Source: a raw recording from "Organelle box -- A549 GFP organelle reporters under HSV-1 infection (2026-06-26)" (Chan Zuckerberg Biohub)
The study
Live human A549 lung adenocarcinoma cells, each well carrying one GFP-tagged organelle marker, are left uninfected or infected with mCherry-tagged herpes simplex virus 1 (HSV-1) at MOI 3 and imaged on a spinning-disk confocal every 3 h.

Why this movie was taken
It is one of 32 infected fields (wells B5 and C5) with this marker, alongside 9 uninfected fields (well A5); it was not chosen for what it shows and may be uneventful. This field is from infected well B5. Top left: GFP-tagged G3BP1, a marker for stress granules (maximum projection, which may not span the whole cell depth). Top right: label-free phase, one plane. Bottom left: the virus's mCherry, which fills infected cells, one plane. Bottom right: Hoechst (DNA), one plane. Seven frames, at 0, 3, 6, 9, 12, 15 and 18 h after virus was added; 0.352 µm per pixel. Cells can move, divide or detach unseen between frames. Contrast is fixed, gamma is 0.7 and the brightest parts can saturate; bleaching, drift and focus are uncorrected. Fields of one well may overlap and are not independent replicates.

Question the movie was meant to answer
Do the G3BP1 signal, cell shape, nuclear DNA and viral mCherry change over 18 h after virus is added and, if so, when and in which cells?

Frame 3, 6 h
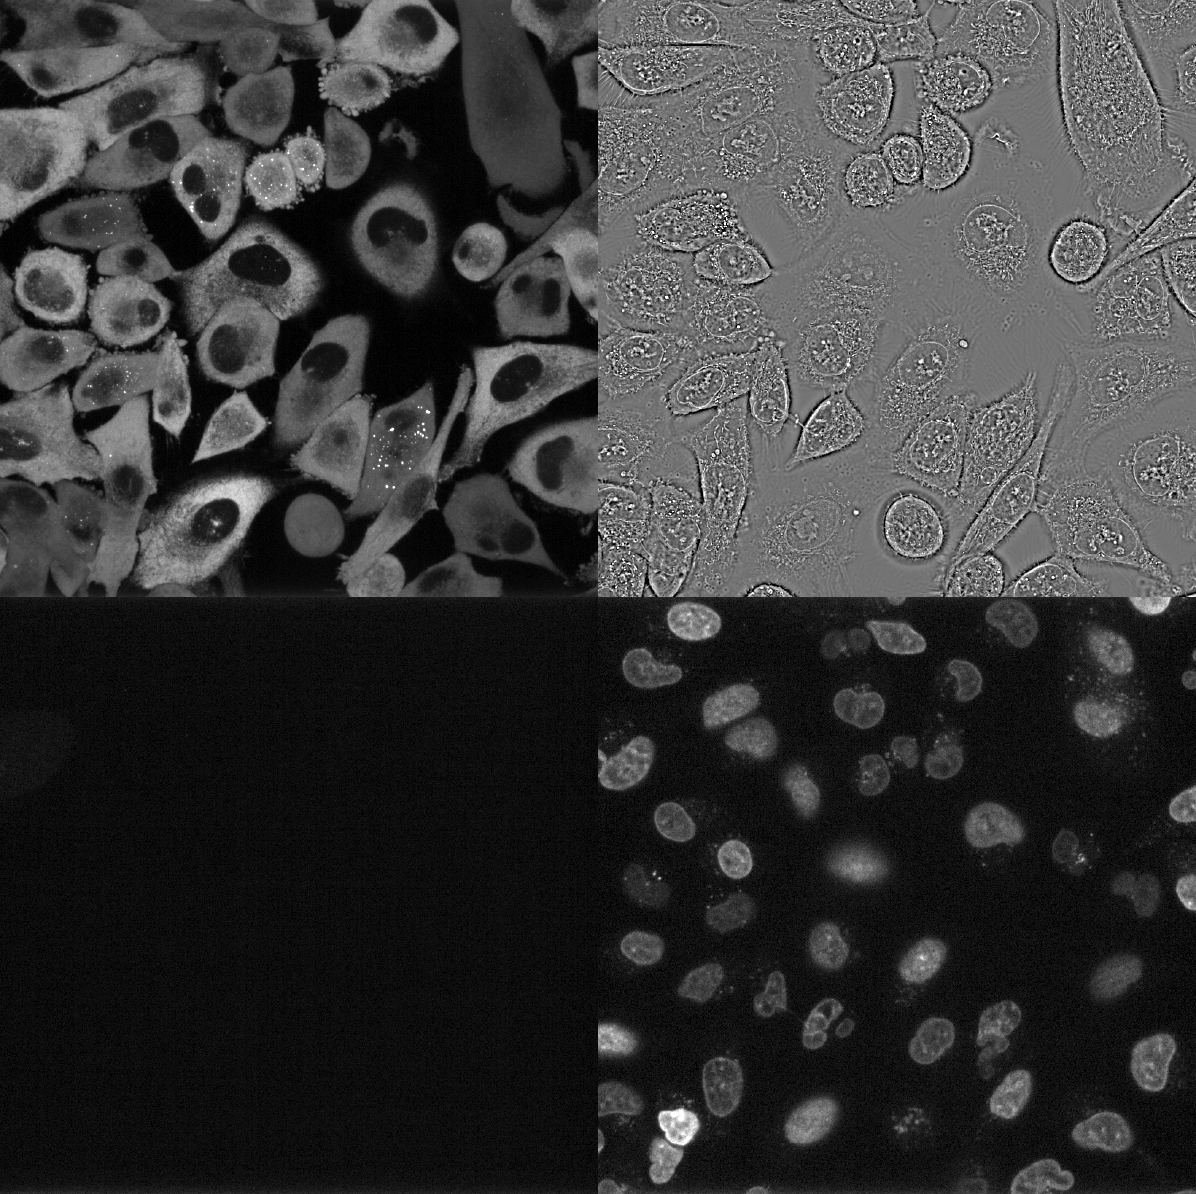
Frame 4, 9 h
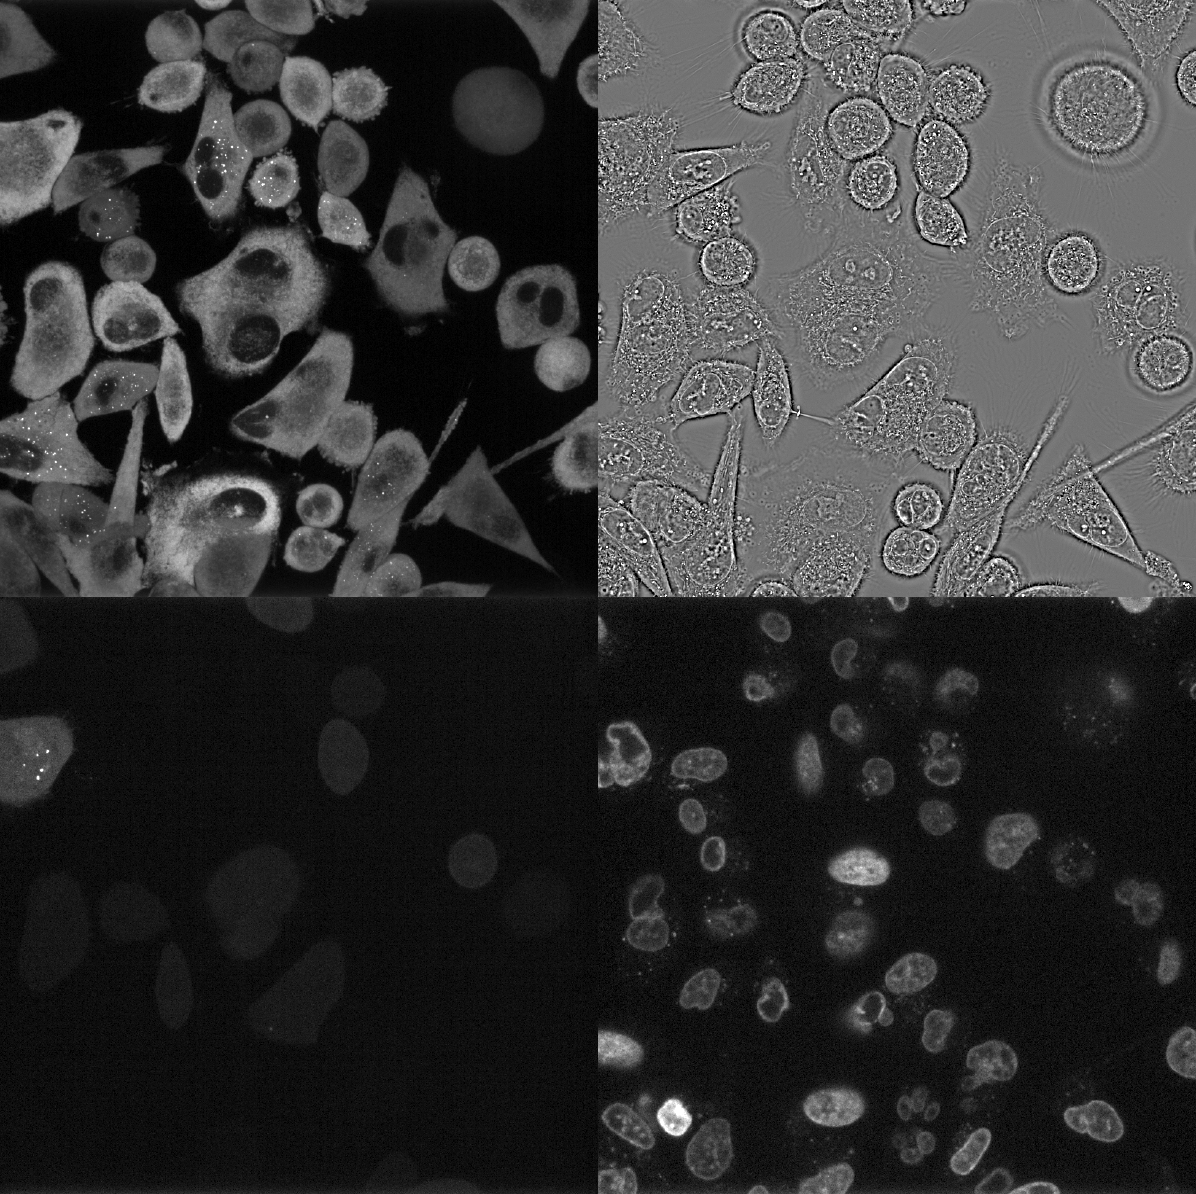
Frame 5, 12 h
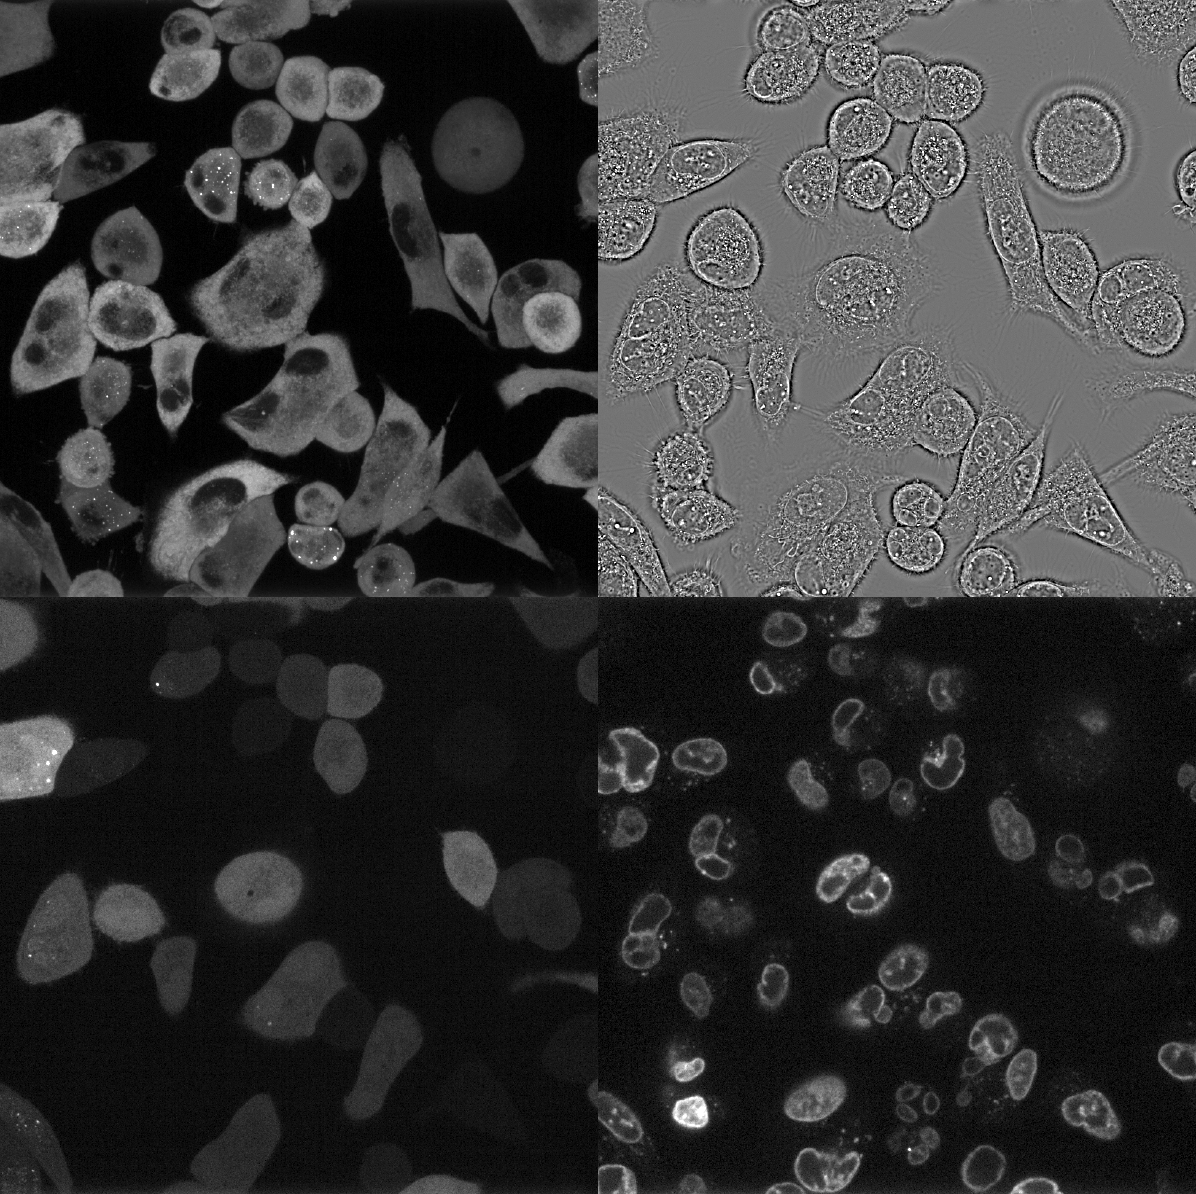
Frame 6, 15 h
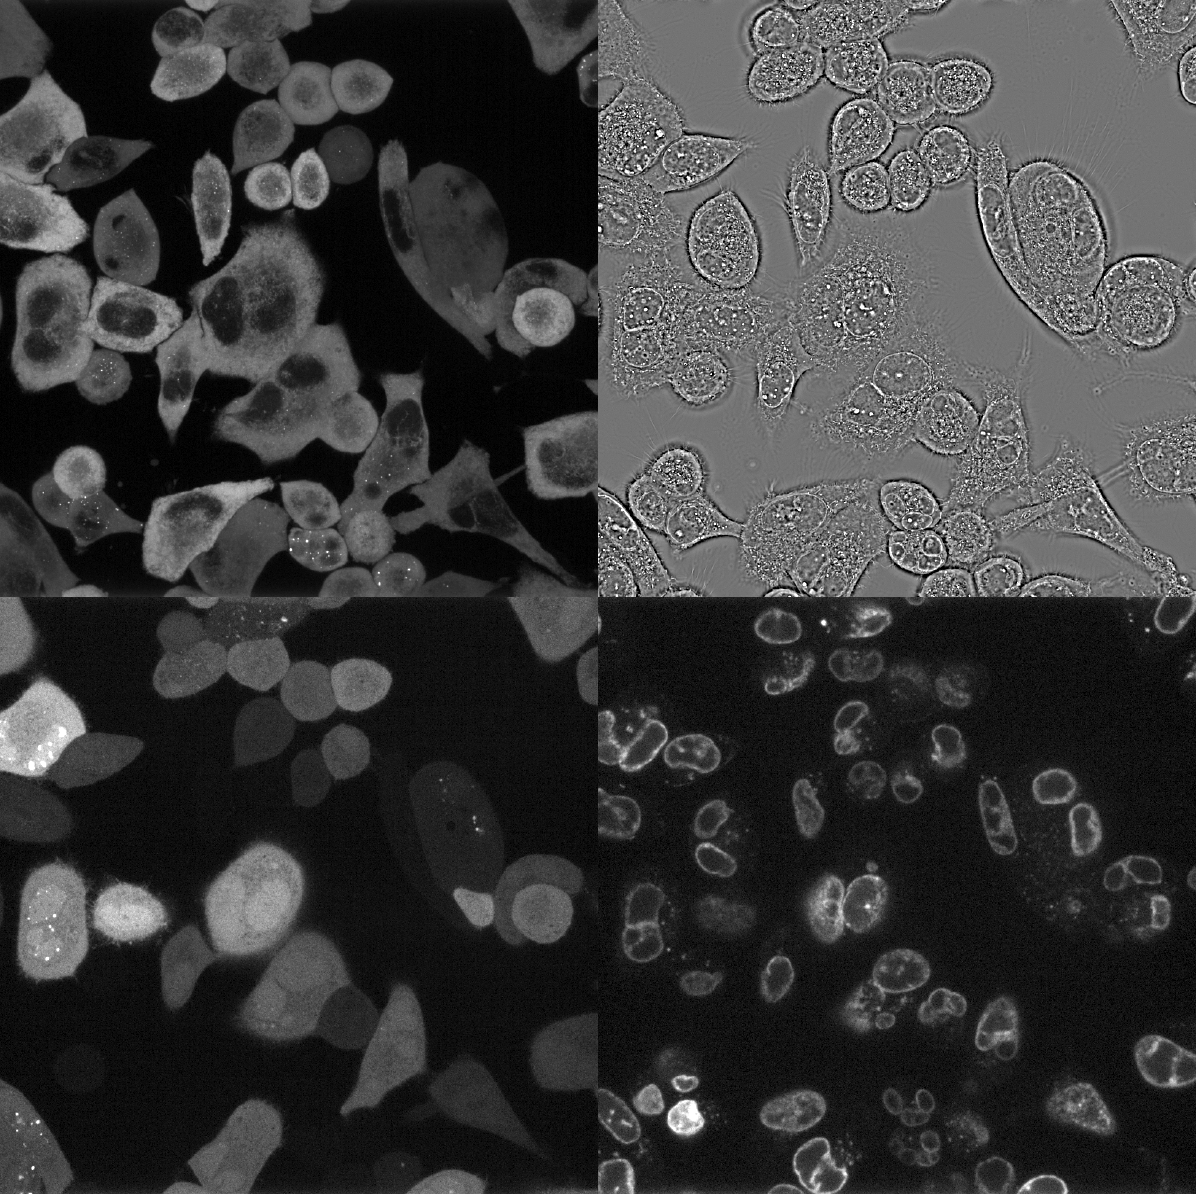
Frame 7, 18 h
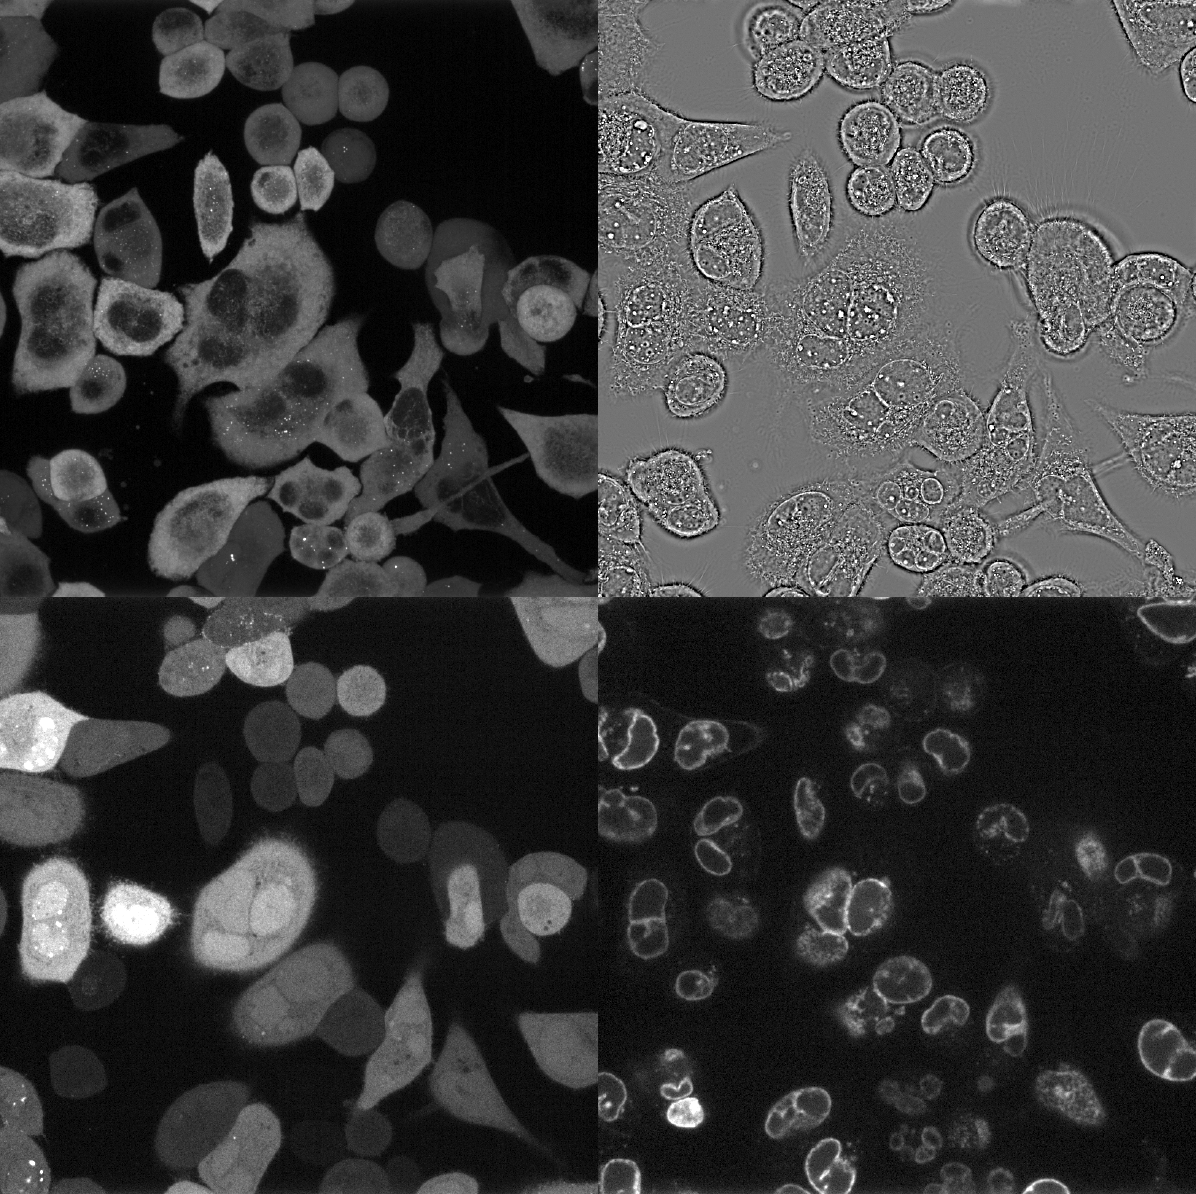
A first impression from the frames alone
Infected neighbours appear to fuse step by step into syncytia, which are among the brightest mCherry cells. Seen: three neighbouring pairs share an outline with two nuclei by 9 h, and the central cell holds three nuclei by 18 h after a slender neighbour loses its own outline. Nuclei gather side by side. Known: gB, gD, gH/gL or gK changes can make HSV-1 syncytial, and many strains do not fuse cells readily. Inference: this tagged strain or A549 cells favour fusion. Pooling of genomes or reporter may also explain the brightness, or the more highly expressing cells may be the ones that fuse.

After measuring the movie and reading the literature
A few herpes-infected lung cells appear to fuse
In this film of lung cells infected with herpes simplex virus, five mergers left four cells with two or three nuclei each, mostly by 9 hours, but only two of those four were among the brightest for the viral reporter at 18 hours and one showed no reporter at all.

First, what is missing. There is no membrane label, dye-mixing test, glycoprotein block or virus sequence, and the fraction of touching cells that fuse was not counted. Cell mergers can be seen; their cause cannot be tested.

Five mergers produce four multinucleate cells in this field. Three pairs with separate outlines at 6 h share one at 9 h. A slender cell joins the central cell between 15 and 18 h, and a pair the first reader did not list merges between 9 and 12 h. In the three fused cells measured, nuclei draw together, from 29 to 9.5 µm in the central cell between 6 and 12 h, partly before merging is complete.

The best single case is the slender cell: its mCherry is 148 against about 400 at 15 h, and at 18 h it is gone as an object, a third nucleus has appeared, and mCherry is 399-456. It is the only one of five events with two reporter levels beforehand. The first three pairs had no detectable mCherry before 9 h, so level mCherry afterwards is weaker evidence, and GFP was not level in the left and lower bodies. GFP, a maximum projection, also failed to show the boundary of an unfused contrast pair whose mCherry step persisted at all four times from 9 to 18 h. The claim therefore rests on agreement of GFP outline with single-plane mCherry, Hoechst and, where checked, phase.

Apparent mergers occur in all three other infected fields opened, in crops chosen because they looked fused. Two uninfected fields, one well, showed none by eye, although they contain multinucleate and dividing cells.

The brightness claim is half right. At 18 h fused cells rank 2nd, 3rd, 12th and last of 36 patches; the brightest is unfused. Against my reading, the central cell was third of 12 regions at 9 h, fused cells sat at the top at 12 h, and a bright multinucleate top-left cell of unresolved origin was probably undersampled. The left fused cell equalled its unfused neighbour at 9 h, 17 and 17. Four fused cells cannot settle whether pooling or preferential fusion matters.

Fusion and nuclear gathering by HSV-1 are known. PMC10675736 describes strong and weak fusing isolates, and PMC5962101 says fusion is normally rare. What remains is a live record in A549 and one lead: a merged pair with no measurable reporter. It needs a membrane label, faster frames and a stain for viral protein.

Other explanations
(a) Overlap or tight abutment in the GFP projection. For: the GFP projection can hide boundaries, as in the contrast pair and at 15 h in event 4. Against: mCherry, Hoechst and phase are single planes and agree on one body. About 9% as the explanation of all events, up to 25% for the lower pair alone.

(b) Failed division or pre-existing multinucleate cells. For: both uninfected fields contain divisions and multinucleate cells. Against: in the 5 events the partners were separate cells in the preceding frame. About 2%.

(c) Lobed nucleus of one cell counted as two. For: infected nuclei are often lobed, and the third nucleus in event 4 moved about 19 µm unseen. Against: a separate cell disappears at the same time. About 1% for all events, about 10% for event 4.

(d) Brightness caused by fusion or pooling: about 15%. (e) Brighter cells fuse more readily: about 15%. For both: 2 of 4 fused cells are in the top 3 at 18 h and fused cells are at the top at 12 h. Against: the unfused brightest cell, the reporter-negative fused cell, and left fused cell equal to its unfused neighbour at 9 h. With n = 4, chance variation is enough.

(f) Fusion from incoming virus without new synthesis: about 10%, untested; the 6-9 h delay makes it less likely (inference).

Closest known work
PMC10675736 (opened, passages read), nearest: HSV-1 isolate HB94 fuses cells strongly with nuclei closely gathered, while HN19 shows only a small portion of membrane fusion. Same: fusion with nuclear gathering, and limited fusion by some isolates. Differs: MOI 0.01, fixed at 24 h, Vero cells in the syncytial assay, no live tracking.

PMC5962101 (opened, passages read): states that cell fusion rarely occurs in HSV-1 infections; gB, gK, UL20 or UL24 changes, or salubrinal on wild-type virus, give syncytia; with salubrinal, fusion rises with MOI. Same: fusion among infected cells within 18 h. Differs: drug treatment, fixed ZO-1 stain.

PMC13556964 (opened, passages read): review of syncytium-forming HSV-1.

PMC5671993, PMC7326776, PMC5977213 (abstract openings in search results only, not opened): expression variability or recombination.

Left as new: only a live record of small mergers in reporter A549 cells, which I did not find in print in five searches.

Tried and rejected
Correction to my own reading of a check: its region coordinates are (x,y). The region at (339,122) is a top pair of cells, not the left pair's neighbour; that neighbour is (131,315) at 17 and the left fused cell is (53,334) at 17.

GFP-step loss as a stand-alone test: rejected, because the unfused contrast pair shows no GFP dip.

GFP mixing arithmetic: not usable; GFP falls across the field and several patches hit nuclei or background.

Multinucleate fraction in infected against uninfected fields, the first reader's refutation test: not counted, because lobed nuclei make end-point counts unsafe and controls contain multinucleate cells.

Fraction of touching pairs that fuse: not counted.

mCherry regions by threshold: touching cells join, so hand patches, not blinded, were used at 18 h.

Artefacts: the GFP maximum projection could hide boundaries, so mCherry, Hoechst and phase planes were required. Gamma was undone. Saturation is 0.44% of the mCherry panel at 18 h and nearly none at 9-12 h, so it does not make the 9 h profiles level. Sampling every 3 h means the act of fusion is never seen.

